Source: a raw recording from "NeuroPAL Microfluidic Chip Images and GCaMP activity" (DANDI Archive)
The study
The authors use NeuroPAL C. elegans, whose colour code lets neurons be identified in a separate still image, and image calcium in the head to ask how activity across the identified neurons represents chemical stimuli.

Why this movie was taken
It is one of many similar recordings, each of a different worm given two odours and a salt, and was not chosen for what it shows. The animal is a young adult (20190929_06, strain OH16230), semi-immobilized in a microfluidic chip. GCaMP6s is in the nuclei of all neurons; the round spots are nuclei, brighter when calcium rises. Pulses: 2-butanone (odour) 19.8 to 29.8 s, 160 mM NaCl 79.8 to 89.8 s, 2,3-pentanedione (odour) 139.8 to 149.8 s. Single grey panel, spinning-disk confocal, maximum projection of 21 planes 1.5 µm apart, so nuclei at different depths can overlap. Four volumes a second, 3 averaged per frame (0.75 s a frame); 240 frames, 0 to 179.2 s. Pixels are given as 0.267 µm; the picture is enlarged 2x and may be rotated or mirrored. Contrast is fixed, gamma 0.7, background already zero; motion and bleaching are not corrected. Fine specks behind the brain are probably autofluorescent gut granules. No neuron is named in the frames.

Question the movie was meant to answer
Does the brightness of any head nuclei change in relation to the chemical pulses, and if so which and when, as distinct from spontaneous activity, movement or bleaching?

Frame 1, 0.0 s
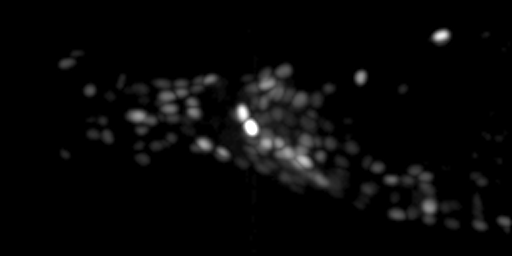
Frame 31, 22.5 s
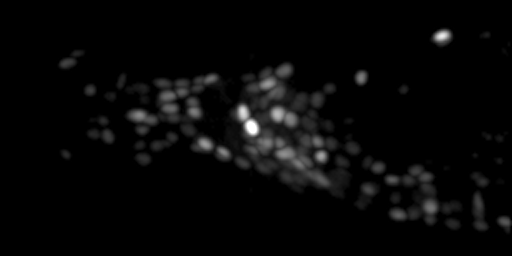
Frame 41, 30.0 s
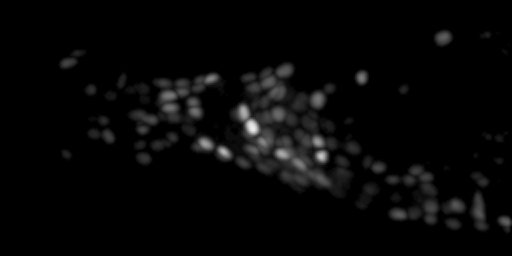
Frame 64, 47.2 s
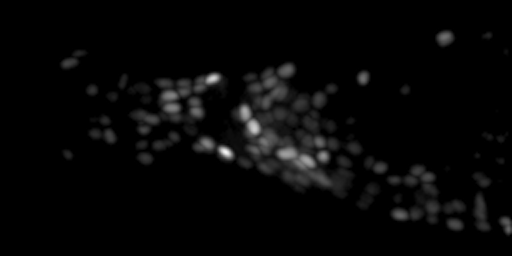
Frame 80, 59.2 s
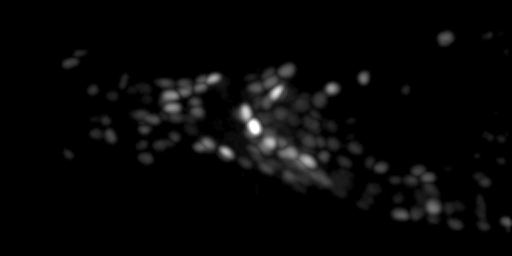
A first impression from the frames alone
A second, distant neuron seems to share the anterior neuron's two-minute off period and its return as pentanedione leaves. Seen: this dorsal nucleus is clearly brighter than its neighbours at 0 to 22.5 s, has dimmed by 30 to 35 s, and stays level with them to 138 s. It is bright again at 152.2 s and decays slowly to the end. The notes report almost the same course for a neuron on the far side of the neuropil, which was lost during butanone, low for about two minutes, and returned from 149.2 to 150.0 s. Neighbours of both cells hold steady and the switch is not the bright-pair cycle, which reversed several times in between. Inference: the two cells may share a slow, two-level drive that butanone ended and pentanedione removal restored, or they may be sister cells or electrically coupled. The notes did not describe the dorsal cell.

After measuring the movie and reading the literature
Two separate worm neurons dim and brighten together
In one worm, two neurons on either side of the brain's nerve ring dimmed together during the first odour, stayed low for two minutes and brightened together at about the end of the last odour, but that is only two shared events, none of five other worms clearly repeats it, and chance or a wider brain state could explain it.

The first reader's sighting is right, in one worm. A nucleus in the dorsal group just behind the nerve-ring gap (DOR) follows the two-level course of a nucleus in the anterior ganglion (ANT). Both fall during butanone, half-way at 25.2 and 25.3 s, stay low for two minutes, and rise half-way at 150.4 and 149.6 s. Of 55 resolved nuclei, 3 make exactly two level changes, and these two are the only distant pair that match. The median nucleus is unchanged across both switches (ratios 1.01 and 0.98) and DOR's position is stable, so drift, focus and bleaching are poor explanations. Projection could still mix depths: an adjacent nucleus leaks a small bump into DOR at 43 s. Averaging to 0.75 s limits timing to a frame, and the excerpt holds only two transitions.

The interpretation is only partly supported. What is seen is two shared events. Cause and mechanism are untested: no cell is named, there is no odour-free control, and replication came out against, 0 of 5 worms. Several measurements weaken the link. DOR rises first at 22.5 s while ANT does not; its off-state correlation with ANT ranks only ninth among nuclei; the order of the two cells differs between events by about a frame; DOR's change is a third as large in ratio. Seven of 33 active nuclei rise near 150 s and three fall near 25 s, so I estimate 0.16 to 0.37 chance partners for ANT in this worm. Coincidence is therefore a serious rival (35%) and a functional link only somewhat likelier (55%).

Removal of pentanedione is not shown to be the trigger. Both cells start to rise in the frame labelled 149.25 s, which averages up to about the recorded end at 149.8 s. That is earlier than expected if removal acts as slowly as clear onset responses in this worm, 1.2-2 s, but off-latency was not measured. The command-like cycle alone is insufficient, since ANT ignores its change around NaCl. One sister worm has several distant cells sharing a two-minute state at times unrelated to a pulse switch, so long shared states are not special to this pair.

The nearest work I opened describes slow clusters of co-active head neurons in a similar preparation. What remains new is one unnamed anterior-dorsal pair with two shared switches. The two source papers could not be read. Naming the cells and using the 4 Hz volumes would settle whether it matters.

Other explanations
1) Coincidence, each cell joining a busy brain-wide transition separately: about 35%. Rough estimate from a check: excluding the pair, 1 of 31 other active nuclei falls and 5 of 31 rise at these times, giving about 0.16 expected chance partners per worm (about 0.37 if DOR is counted); this is not negligible. Against: DOR has exactly these two changes and no others. 2) Overlap, drift, focus, bleaching: about 5%. The median nucleus is unchanged (1.01, 0.98) and the centroid is stable; maximum projection remains untested in depth. 3) Odour-specific OFF to butanone and ON to pentanedione removal: about 10%, overlapping with shared drive; one event each, not repeated in the 2 same-order sisters. 4) Ordinary command-like state: about 10-15%, overlapping with shared drive; against it, ANT ignores the cycle at 45-55 and 80-97 s; for it, rec_16006541 shows several cells sharing a two-minute state. 5) RMED/RMEV pair: unlikely, by inference from position; the cells at (216,78) and (228,151) fit RME better.

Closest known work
Nearest, PMC13661047 (opened, passages): head-wide NeuroPAL-GCaMP6s in a chip; neurons fall into ON, OFF, AVA, RME, SMDD and SMDV clusters, with AVA/RME prolonged, anticorrelated and weakly stimulus-linked. Same: slow shared states of separate head neurons under chemical pulses. What is left as new: one unnamed anterior-dorsal pair in one worm whose two changes do not follow the command-like cycle. PMC10632145 (opened, passages): signal propagation atlas; bilateral partners eight times more likely to be functionally connected, and extrasynaptic peptide signalling links unwired cells; possible mechanism, no such state in the passages read. PMC3145979 (opened, passages): RIH gap-junction hub for CEP, OLQ and FLP; touch, up to 25 s. PMC4854516 (opened, passages): RME and head bending, used for the RME rival. PMC5886693 (not opened): URX/BAG reciprocal control, a lead only.

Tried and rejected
Drift and centroid shift, neighbour overlap by regression, circular-shift null, median-nucleus ratio (nan in a check, repeated properly), command-cycle account, and homologous pairs in five worms by difference maps, candidate-cell correlation, a long-off scan and a two-event matching test. The last two find the known pair in the main movie, but resolve only 54-67 nuclei per movie, so a homologue may be missed. High correlations in a check were largely shared bleaching (inference); the top detrended pair I traced in 06548 is a pair of odour-pulse responders. Withdrawn from my first draft: that the return is shown to precede the pulse end, and that within-off-state correlation supports the pair.

